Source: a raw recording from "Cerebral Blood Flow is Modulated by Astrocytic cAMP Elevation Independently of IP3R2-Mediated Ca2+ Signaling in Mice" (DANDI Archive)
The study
Astrocytes wrap the brain's blood vessels. The authors ask whether raising astrocyte cAMP changes vessel diameter, and whether this needs calcium release through the IP3 receptor type 2 (IP3R2). Mouse cortical astrocytes express bPAC, a bacterial enzyme that makes cAMP under blue light, delivered by AAV.

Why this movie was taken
It is one of many recordings of IP3R2 wild-type and knockout mice given light; this is a wild-type female, about 15 weeks, awake. Somatosensory cortex is seen from above with a one-photon macroscope. Albumin-mScarlet labels plasma, so surface vessels are bright; astrocytes, cAMP and calcium are not shown. Left: fluorescence. Right: smoothed change from the first 14 s average, -5% (black) to +5% (white), mid-grey none. Bright lines along both walls mean widening, dark lines narrowing, one of each movement. Blue light is on from 14.2 to 15.2 s; its camera leak can dim all vessels. The excerpt covers 0 to 89.4 s, 150 frames about 0.6 s apart, each averaging three raw frames (5 Hz). Small sideways shifts were corrected and broad brightness changes divided out. No scale is recorded; the view may be rotated or mirrored.

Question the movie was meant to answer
Does the diameter of surface vessels change around the blue-light pulse, and if so in which vessels, in which direction and when?

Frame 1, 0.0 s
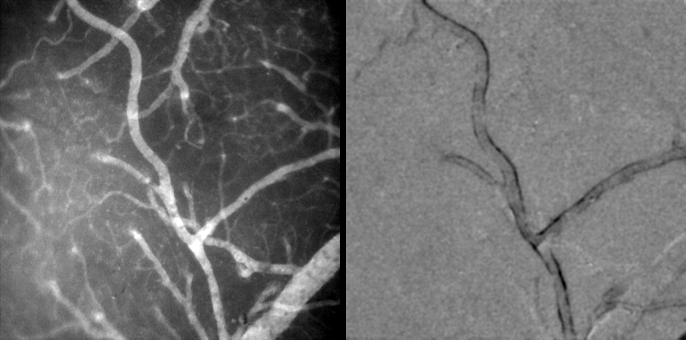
Pial vessels spread over the awake mouse's somatosensory cortex, their plasma filled with albumin-mScarlet. Arteries carry smooth muscle whose tone sets their calibre and so the blood supply below; veins have thinner, more passive walls. Several vessels end bluntly in a bright spot, probably where they dive into or rise out of the cortex. Astrocyte endfeet, unseen here, ensheathe vessels within the tissue and approach those at the surface from below. The light pulse at 14.2 s should make bPAC raise astrocyte cAMP, testing whether that signal alters muscle tone. Since this animal has IP3R2, its astrocytes can still release calcium through that receptor; one recording cannot show whether they need it.

Tone is already changing without the blue light. The long, branching vessel and its side branches are narrower than their 14 s average, with dark lines along both walls over much of their length; where one wall dominates, slight movement may add to it. This coordinated change suggests an artery, probably in spontaneous vasomotion or an arousal-linked fluctuation, and implies that it will be wider later in the baseline. The broadest vessel, probably a vein, shows only faint, uneven edge changes, as do most other vessels. Any light response must exceed this spontaneous variation.

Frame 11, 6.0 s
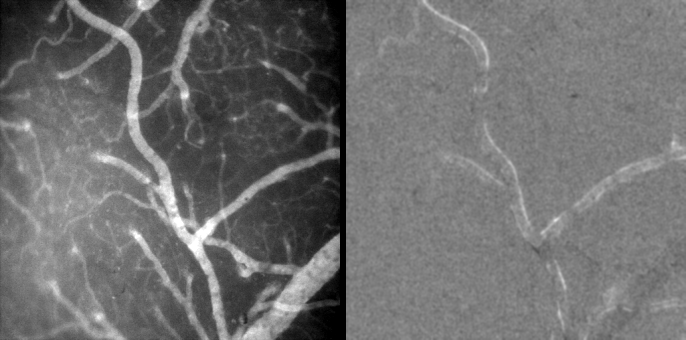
The artery switches from constricted to dilated before any blue light, as its below-average calibre at the start predicted. The path is not smooth but runs through two quick cycles: the trunk and side branches recover to about baseline width at 1.2 s, narrow by 6 to 13% at 2.4 s, recover again at 3.6 s, narrow at 4.8 s, and by 6.0 s are 3 to 5% wider than their baseline average. The right-hand branch now has bright lines along both walls. The trunk widens more patchily, often on one side, so slight movement probably contributes there, and the segment below the junction recovers least in each cycle.

Because the connected branches change together while the veins barely do, the smooth muscle probably relaxes along the whole arterial tree, perhaps with an arousal fluctuation or a small movement by the awake mouse. Swings about 2.4 s apart are quick for slow vasomotion alone, so breathing or pressure changes, undersampled here, may add to them. A focus shift is unlikely, since it should also change the broad, probable vein, whose width stays within about 1%.

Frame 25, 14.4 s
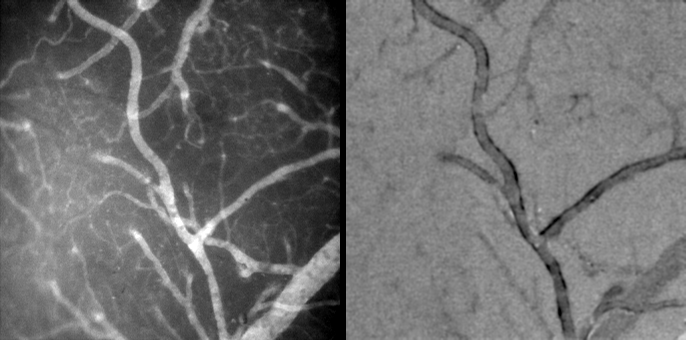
The arterial tree keeps cycling between dilation and constriction, and it is already narrowing when the blue light arrives. Trunk and side branches are wide at 6.6 to 7.2 s, narrow briefly at 8.4 s except below the junction, and are wider still at 10.8 to 11.4 s, by 8 to 16%, with bright lines along both walls. By 12.6 s the upper trunk and branches are narrow again while the lower trunk is still slightly wide. The paired walls along connected branches favour real changes in smooth muscle tone over movement. These two dilations are nearly 5 s apart, faster than the classic vasomotion near 0.1 Hz, so arousal or small movements may contribute. The broad, probable vein shows no matching cycle.

At 14.4 s, just after the pulse begins, the artery's walls are darkest, but its whole lumen, the vein and small vessels also dim, as expected from light leak. The artery is nevertheless really narrower, by about 7 to 11%, whereas the vein keeps its width. This constriction began before the pulse and is no deeper than the one at 2.4 s, and a few tenths of a second is probably too soon for cAMP made in astrocytes to alter muscle tone. No light response can be claimed yet.

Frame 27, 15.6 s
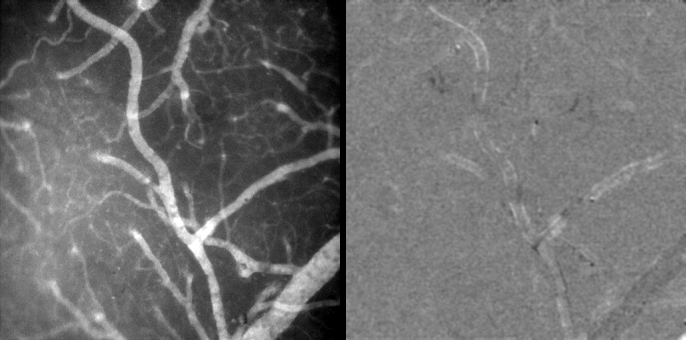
The artery relaxes from its narrowed state to slightly above its baseline width within about 1.2 s. At 15.0 s the trunk and right-hand branch still have dark walls, strongest near the junction, but much fainter than before. The probable vein stays about as dim as at 14.4 s, so fading light leak alone does not explain the arterial recovery, and some of the earlier arterial darkening was probably real constriction.

By 15.6 s, after the light has ended, paired bright lines mark the upper trunk, the side branch and much of the right-hand branch. Below the junction one wall is still dark, so dilation there is incomplete or slight movement is mixed in. The vein shows no clear paired widening.

This widening is modest, resembles the swings before the pulse and comes roughly when the next was due. It is probably the same spontaneous cycle; an early cAMP effect cannot be excluded, but needs a larger or longer-lasting change.

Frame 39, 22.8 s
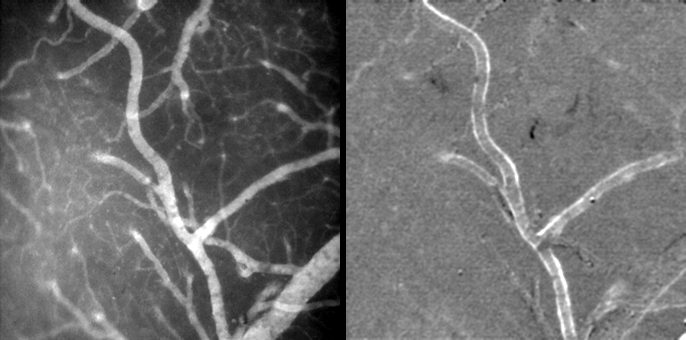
The arterial tree relaxes in steps and by 22.8 s is about 9 to 17% wider than its baseline average, slightly more than in any swing noted so far, making this the first plausible response to the light. The widening at 15.6 s did not last: by 16.8 s the trunk and branches narrow again, supporting a spontaneous cycle. They pass baseline width at 18.0 s and are clearly wide at 19.8 s. At 21.0 s the upper trunk, side branch and right-hand branch fall back to baseline, while the trunk below the junction stays 6 to 8% wide; then the whole tree dilates, with bright lines along both walls.

The arterial smooth muscle is therefore probably relaxing throughout the tree. The delay of about 5 s would suit astrocytes raising cAMP and then releasing a dilating signal, but arousal could do the same, and strong blue light by itself relaxes surface arterioles in mice without any light-sensitive protein (PMC5290324). The probable vein brightens along one edge and darkens partly along the other, suggesting slight displacement rather than widening.

Between 21.0 and 22.2 s one limb of a small capillary loop, just beyond a blunt-ended vessel, abruptly loses plasma signal while its other limb does not. Red cells probably entered a limb that had held mostly plasma; whether the dilation prompted this is unknown.

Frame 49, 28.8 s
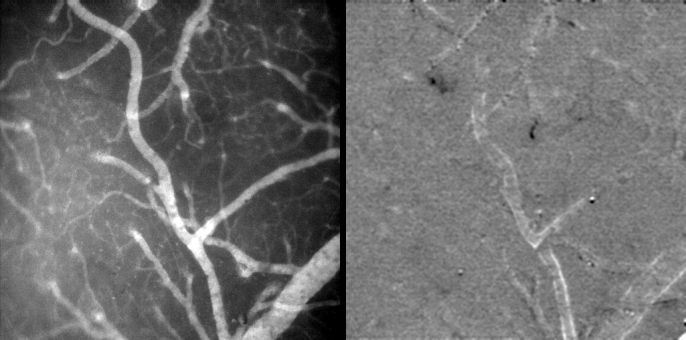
The arterial tree stays dilated through most of this interval, but the swings continue on top of it. Widths peak at 23.4 and 27.6 s, by about 10% in the branches and 23% in the trunk below the junction, with bright lines along both walls. Dilation eases between them at 24.6 s, most clearly in the upper trunk, side branch and outer right-hand branch. By 28.8 s these are back near baseline, while the trunk below the junction stays 8 to 10% wide.

The notable feature is the raised floor: before the light, the troughs fell below average width, whereas those at 24.6 and 28.8 s do not. Smooth muscle tone has therefore probably dropped overall while its rhythm persists. This strengthens the case for a response to the light, though arousal could do the same. The quick fall after 27.6 s may be another trough rather than the end of dilation.

The probable vein widens slowly by about 2% and, unlike the artery, does not fall back at 28.8 s, when both its edges are faintly bright. Its thin, compliant wall is probably yielding passively as more blood flows through, although so small a change needs caution.

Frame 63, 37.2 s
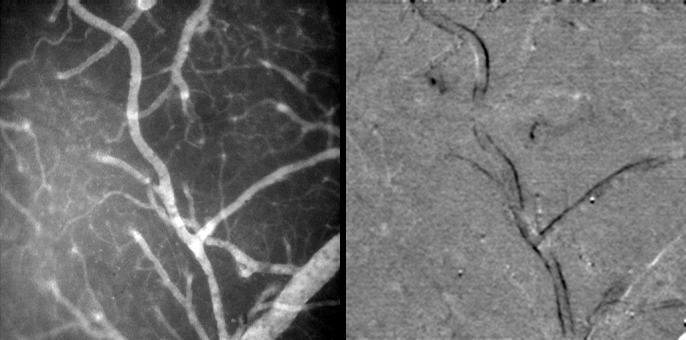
The arterial tree ends its sustained dilation and returns to a more constricted state. A last strong dilation at 30.0 to 30.6 s, with paired bright walls along the trunk and right-hand branch, confirms that 28.8 s was only a trough. By 31.8 s most of the tree is below baseline width, and narrowing recurs at 34.2 and 37.2 s. In between, at 33.0 and 35.4 s, the upper trunk and side branch widen by about 5%, while the trunk below the junction reaches at best its baseline width.

Both peaks and troughs have therefore dropped, so the smooth muscle is probably regaining tone, slightly beyond its baseline average, while its rhythm continues. The raised floor lasted roughly 10 s. Breakdown of cAMP after the brief pulse could explain its end; so could waning arousal.

The probable vein is widest at 30 to 34 s, by about 2.5%, and stays wide even as the artery narrows, easing to about 1% by 37.2 s. A vein that fills and empties slowly behind the artery fits this better than displacement alone, since both edges brighten, although one edge becomes stronger as the vein also shifts slightly.

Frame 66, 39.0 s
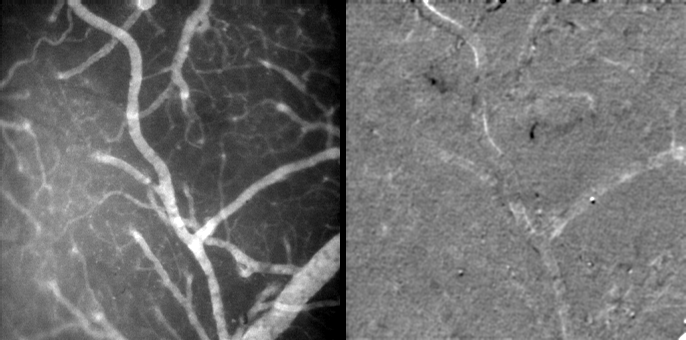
The arterial tree relaxes again, regaining about its baseline width and slightly exceeding it in places. The dark walls fade stepwise from 37.2 to 38.4 s, with the trunk below the junction recovering last, and are nearly gone at 39.0 s. The right-hand branch then brightens across its lumen rather than along two crisp walls, so it probably holds a little more plasma, though a focus change could look similar. The upper trunk has mostly one bright wall, which suggests some displacement.

Recoveries at 33.0, 36.0 and now 39.0 s put the rhythm near 3 s, and this one is far weaker than the dilation at 30.0 s. It probably continues the spontaneous cycling rather than renewing the possible light response.

The probable vein's bright edge persists through 38.4 s, then largely fades. Over that time the right-hand branch was dark on the corresponding side, so a uniform shift cannot explain both; local displacement or slight venous filling remains possible.

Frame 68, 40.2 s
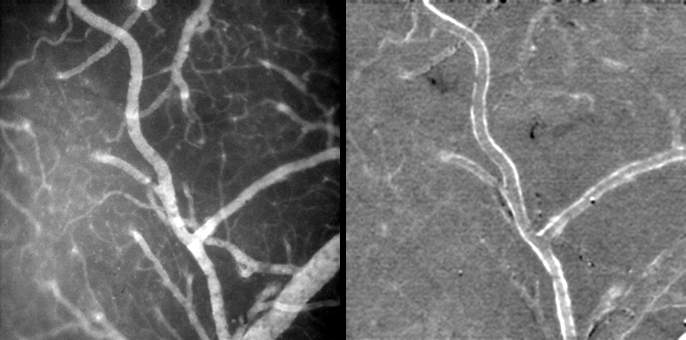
The arterial tree dilates strongly and almost at once along its length, so the 39.0 s recovery was the start of a large dilation, and my reading of it as a weak spontaneous peak was premature. By 39.6 s paired bright lines already follow the trunk, side branch and right-hand branch; by 40.2 s they are stronger, especially in the trunk below the junction. Widening on both walls of differently oriented branches argues against displacement.

The smooth muscle is probably relaxing throughout the tree, although so fast a rise may also include pulsation or a pressure change. Coming about 26 s after the pulse began and after a constricted phase, this dilation is hard to assign to light: arousal or movement could trigger it, while a late astrocyte effect remains possible. It also weakens the case that the earlier sustained dilation was light-specific, unless this one proves part of a prolonged response.

The probable vein shows only faint edge lines.

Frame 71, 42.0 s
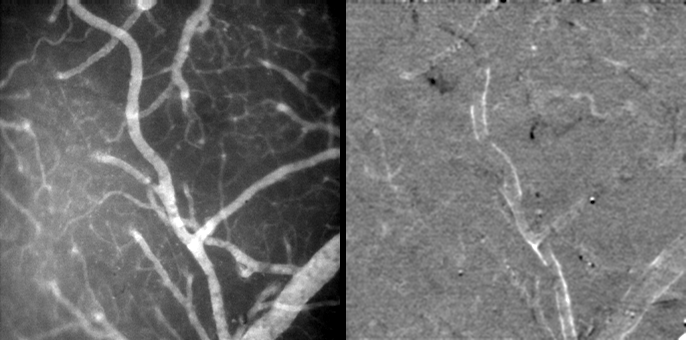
The arterial tree holds its large dilation only briefly, then constricts back toward baseline within about 1.2 s. It is widest at 40.8 s, by about 12 to 23%, and eases at 41.4 s, most in the side branch and upper trunk. By 42.0 s the uppermost trunk, side branch and right-hand branch are near average width, while the trunk above the junction is still about 5% wide and the trunk below it 9 to 14% wide.

The branches also lost their dilation before this trunk segment at 28.8 s, so smooth muscle probably regains tone unevenly along the tree. Such a quick fall again suggests that pressure or pulsation adds to active constriction. A dilation lasting about 2 s fits one large cycle of the ongoing rhythm better than a renewed sustained response, but 42.0 s may be only a trough with a raised floor, as at 28.8 s.

The probable vein has faint bright lines along both edges, in line with the roughly 2% widening it has largely kept. Its lumen brightens as the artery narrows, but so does tissue without large vessels, so this gives no evidence of extra filling.

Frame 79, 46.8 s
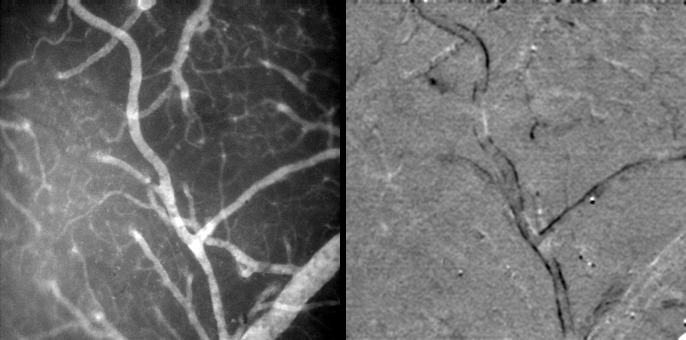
The arterial tree completes its fall from the 40 s dilation and swings into constriction, so the smooth muscle has regained tone rather than keeping a raised floor, and 42.0 s was not a trough within a sustained response. By 42.6 s the uppermost trunk, side branch and right-hand branch are already dark, while the trunk at and below the junction is still partly wide. That lower segment then darkens by 43.8 s, just as the upper trunk recovers, and at 45.0 s it lags again as the upper trunk and right-hand branch widen modestly. The rhythm is thus not perfectly synchronous, perhaps because contraction spreads along the wall or segments relax at different speeds.

By 46.8 s dark walls run along most of the trunk, while the right-hand branch darkens mainly on one wall, so some displacement is mixed in. About 32 s after the pulse began, no lasting light effect is evident.

The probable vein keeps faint bright edges throughout, stronger on one side, without following the arterial swings; slow drift or slight filling could explain them.

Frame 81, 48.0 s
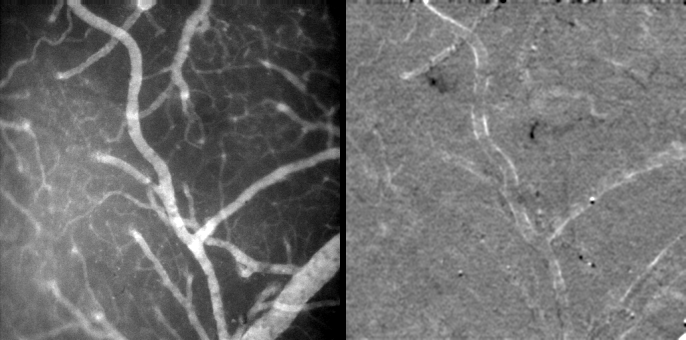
The arterial tree relaxes out of its 46.8 s constriction and becomes modestly wider than its baseline average within 1.2 s, so that narrowing was another trough of the ongoing rhythm. By 47.4 s the dark walls have mostly faded and the uppermost trunk is already bright along one wall, while the trunk below the junction is still slightly narrow. At 48.0 s paired bright lines mark the upper trunk, and the lower trunk now widens faintly too.

The lower segment has lagged in several earlier swings, so this order probably reflects relaxation spreading along the smooth muscle or a segment that responds more slowly. The right-hand branch brightens across its lumen as much as at its walls, so fuller plasma or a focus change may contribute. Coming 3 s after the widening at 45.0 s and weaker than that at 40.2 s, this looks like spontaneous cycling rather than a light effect.

The probable vein stays nearly 2% wider than baseline. One edge is sharper than the other, so slight displacement is mixed in, but both remain brighter than baseline.

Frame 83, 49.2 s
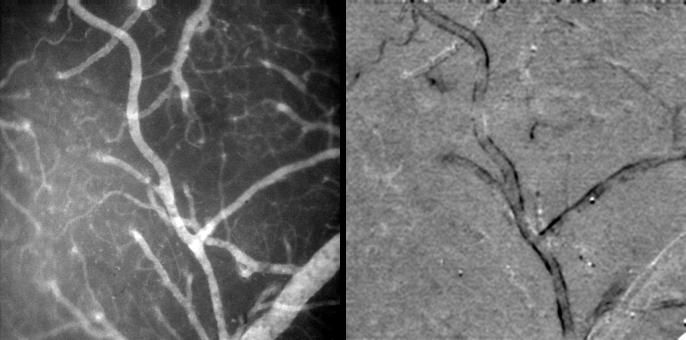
The arterial tree swings from mild dilation into a widespread constriction within 1.2 s, so its smooth muscle is probably contracting again in the same roughly 2 to 3 s cycle. At 48.6 s the upper trunk is only back near baseline, while the lower trunk and inner right-hand branch already have a dark wall. By 49.2 s paired dark walls follow most of the trunk, the left side branch and the outer right-hand branch; the inner right-hand branch remains largely one-sided, so slight displacement contributes there.

The lower trunk crosses below baseline first, although it lagged in several earlier swings. It started less dilated, so this need not mean that contraction began there, but it weakens the idea of a fixed direction of spread.

A thin, winding vessel near the upper trunk darkens too, and so do small vessels beside and across the probable vein, perhaps smaller arteries sharing the drive. The vein keeps its one-sided bright edge without narrowing. About 35 s after the pulse began, this favours spontaneous fluctuation over a light effect.

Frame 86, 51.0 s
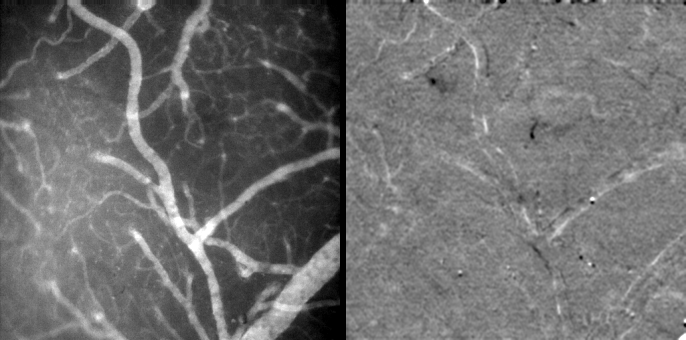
The arterial tree relaxes out of its constriction and regains about its baseline width, with the thinner and more distant parts recovering first. At 49.8 s paired dark walls still follow the trunk, but the left side branch and outer right-hand branch are already fading. Most of the narrowing then disappears by 50.4 s, while the trunk just below the junction keeps dark walls and has only nearly recovered at 51.0 s. That segment has usually recovered late, perhaps because its smooth muscle relaxes more slowly.

Any dilation at 51.0 s is slight: the upper trunk is bright mainly along one wall. The right-hand branch has one dark and one bright wall at 50.4 s, so it has shifted slightly as well as recovered calibre.

The winding vessel near the upper trunk turns from dark to faintly bright, and the small vessels at the probable vein lose their darkening, supporting a shared arterial drive. The vein's one-sided edge barely changes. Recovery 3 s after the 48.0 s peak fits continuing spontaneous cycling, not a renewed light response.

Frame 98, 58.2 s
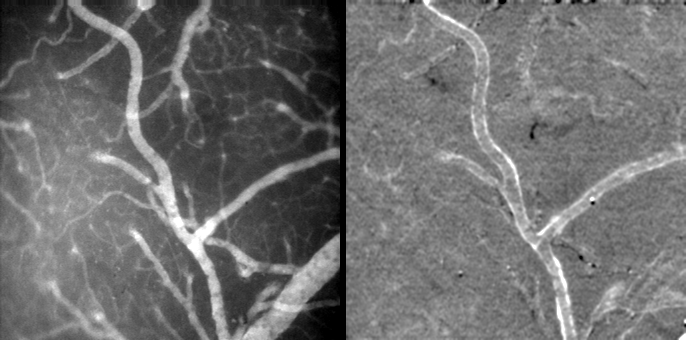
The arterial tree ends a low-amplitude phase with one of its strongest dilations so far. It sits near baseline at 52.2 s, then constricts at 53.4 s, with dark walls along the trunk and the right-hand branch, where one wall dominates and some displacement is likely. Most narrowing fades by 54.6 s, but the trunk below the junction keeps dark walls through 55.8 s, again recovering late.

Relaxation is only slight and patchy at 57.0 s. By 58.2 s paired bright walls follow the entire trunk, side branch and right-hand branch, so smooth muscle tone is probably falling throughout the tree. A small vessel beside the probable vein, dark at 53.4 s, brightens too, perhaps sharing the arterial drive. The vein itself shows no matching widening.

Coming 44 s after the pulse began, a dilation this strong more likely reflects arousal, movement or spontaneous vasomotion than the light. It further weakens the claim that the dilation at 19 to 30 s was light-specific, although that one lasted longer.

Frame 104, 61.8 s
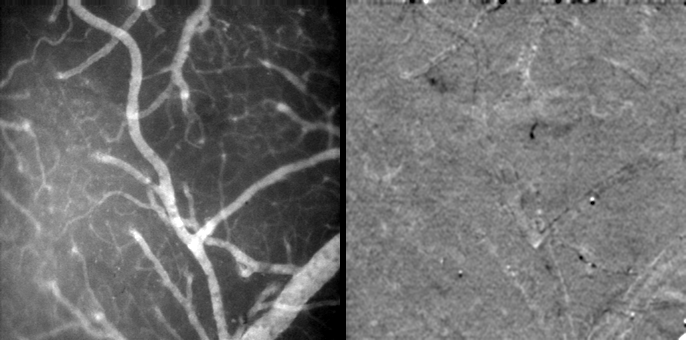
The arterial tree holds its dilation for about 3 s, then loses it in steps as its smooth muscle probably regains tone. Paired bright walls persist at 58.8 s, ease by 59.4 to 60.0 s without falling below baseline, return more weakly at 60.6 s and fade at 61.2 s. By 61.8 s most of the tree is near baseline width, and one wall of the right-hand branch is slightly dark, so mild constriction or displacement is starting there. The trunk below the junction again keeps its dilation longest, supporting slower muscle or uneven tone.

The small vessel beside the probable vein brightens and fades with these peaks, strengthening the idea of a shared arterial drive. The vein shows only faint edge lines, which remain at 61.8 s as the artery narrows.

A briefly raised floor 45 s after the pulse shows that this feature, which I took as support for a light response at 19 to 30 s, need not be light-specific; only that episode's longer duration still sets it apart.

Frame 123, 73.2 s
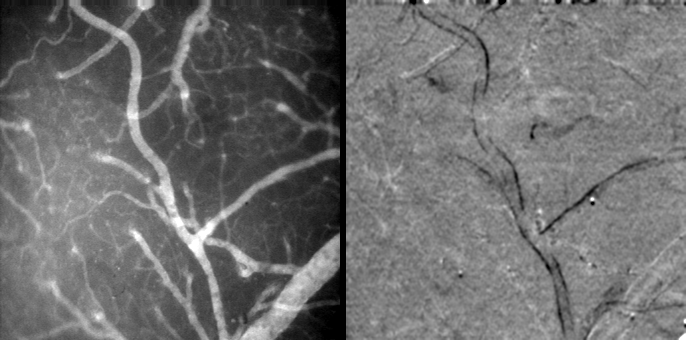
The arterial tree cycles weakly around its baseline width, then ends in a widespread constriction about as deep as several of its earlier troughs. The mild narrowing of 63.6 s gives way to moderate dilation along the trunk and branches at 65.4 s, about 5%, but dark walls return by 67.2 s. Smaller recoveries follow at 67.8 and 70.8 s, with a trough at 69.0 s. At 69.6 s the trunk below the junction is still narrow while the uppermost trunk has one bright wall; the right-hand branch has one dark and one bright wall, so it has mainly shifted. Most of the tree nears baseline at 71.4 s, then by 73.2 s it is 4 to 10% narrow, with paired dark walls along almost the whole trunk and the left side branch.

Smooth muscle is therefore probably regaining tone throughout, perhaps as arousal wanes. A small vessel crossing the probable vein darkens too, fitting a shared arterial drive. The vein, meanwhile, has drifted back to about its baseline width.

Constriction also followed the 19 to 30 s dilation, so such a rebound need not reflect light; at 59 s after the pulse, spontaneous fluctuation is likelier.

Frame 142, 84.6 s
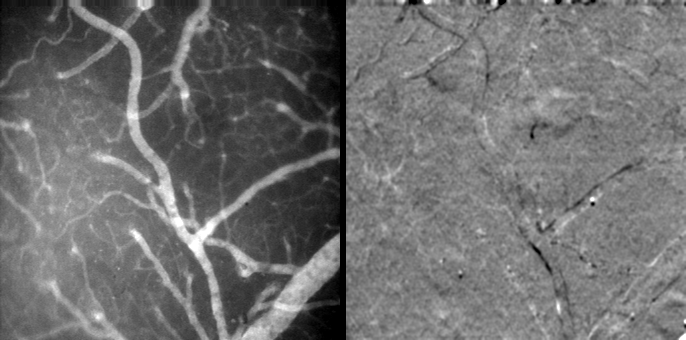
The arterial tree relaxes out of its constriction but stays slightly constricted on average, cycling without another large dilation. Partial recoveries at 74.4, 76.8 to 77.4 and 81.0 s lift the upper trunk and side branch at most about 5% above baseline width. Narrowing returns at 75.6, 78.6, 80.4 and 83.4 s, the last reaching 3 to 11% and about as deep as that at 73.2 s. The trunk below the junction recovers less fully and spends most of this interval below average, so its smooth muscle probably keeps somewhat more tone for now.

Displacement is mixed in. From 76.8 s the right-hand branch mostly has one dark and one bright wall, although its width still rises and falls with the tree. At 84.6 s the lower trunk is dark mainly on one side, with a local bright patch further down, so only its part nearest the junction is still clearly narrow.

The small vessel crossing the probable vein narrows and recovers in the same cycles, again fitting a shared drive. The vein is at or just below its baseline width. Seventy seconds after the pulse, nothing indicates a lasting light effect.

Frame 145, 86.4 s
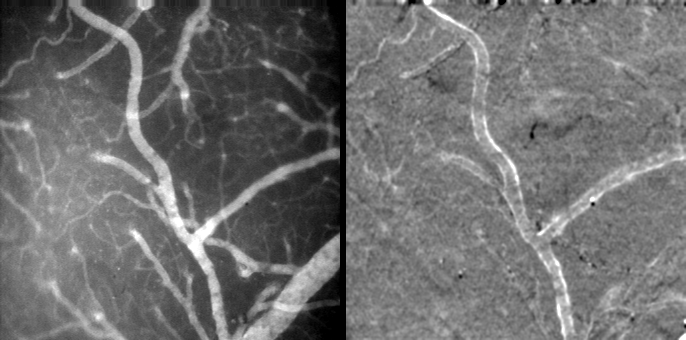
The arterial tree breaks out of its mildly constricted phase with another strong, tree-wide dilation, so the absence of large dilations up to 84.6 s was a pause rather than the end of them. It first narrows slightly more at 85.2 s, when dark walls return to the upper trunk and mark both sides of the trunk below the junction. By 85.8 s the upper trunk and right-hand branch already brighten, while one wall below the junction stays dark; by 86.4 s paired bright walls follow the whole trunk, the right-hand branch and, more faintly, the left side branch, with widths up by about 7 to 14%.

The lower segment again relaxes last, supporting slower muscle or uneven tone there. The winding vessel and a small vessel beside the probable vein brighten too, fitting a shared arterial drive, while the vein does not widen.

Seventy-two seconds after the pulse, arousal, movement or spontaneous vasomotion is the likelier trigger. A sharp rise from constriction, much like that at 40 s, thus probably does not need light.

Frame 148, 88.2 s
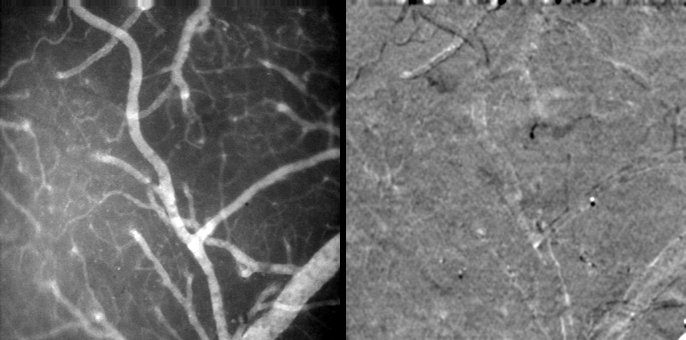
The arterial tree holds its dilation for only about a second, then its smooth muscle probably regains tone, beginning in the upper and outer parts. Paired bright walls are still strong at 87.0 s and weaken by 87.6 s, most in the uppermost trunk and outer right-hand branch. By 88.2 s the uppermost trunk and side branch are slightly narrower than baseline and the right-hand branch is back at it, while the middle trunk is near average and the trunk below the junction is still 4 to 7% wide. That segment again loses its dilation last, although its one-sided edge may include displacement.

The winding vessel and the small vessel crossing the probable vein turn from bright to dark, supporting a shared arterial drive. The vein looks brighter as the artery narrows, as at 42.0 s, but its width does not change and tissue without large vessels brightens in the same way, so there is no sign of delayed filling.

This fall, as quick as that after 40 s, fits spontaneous cycling rather than a light effect.

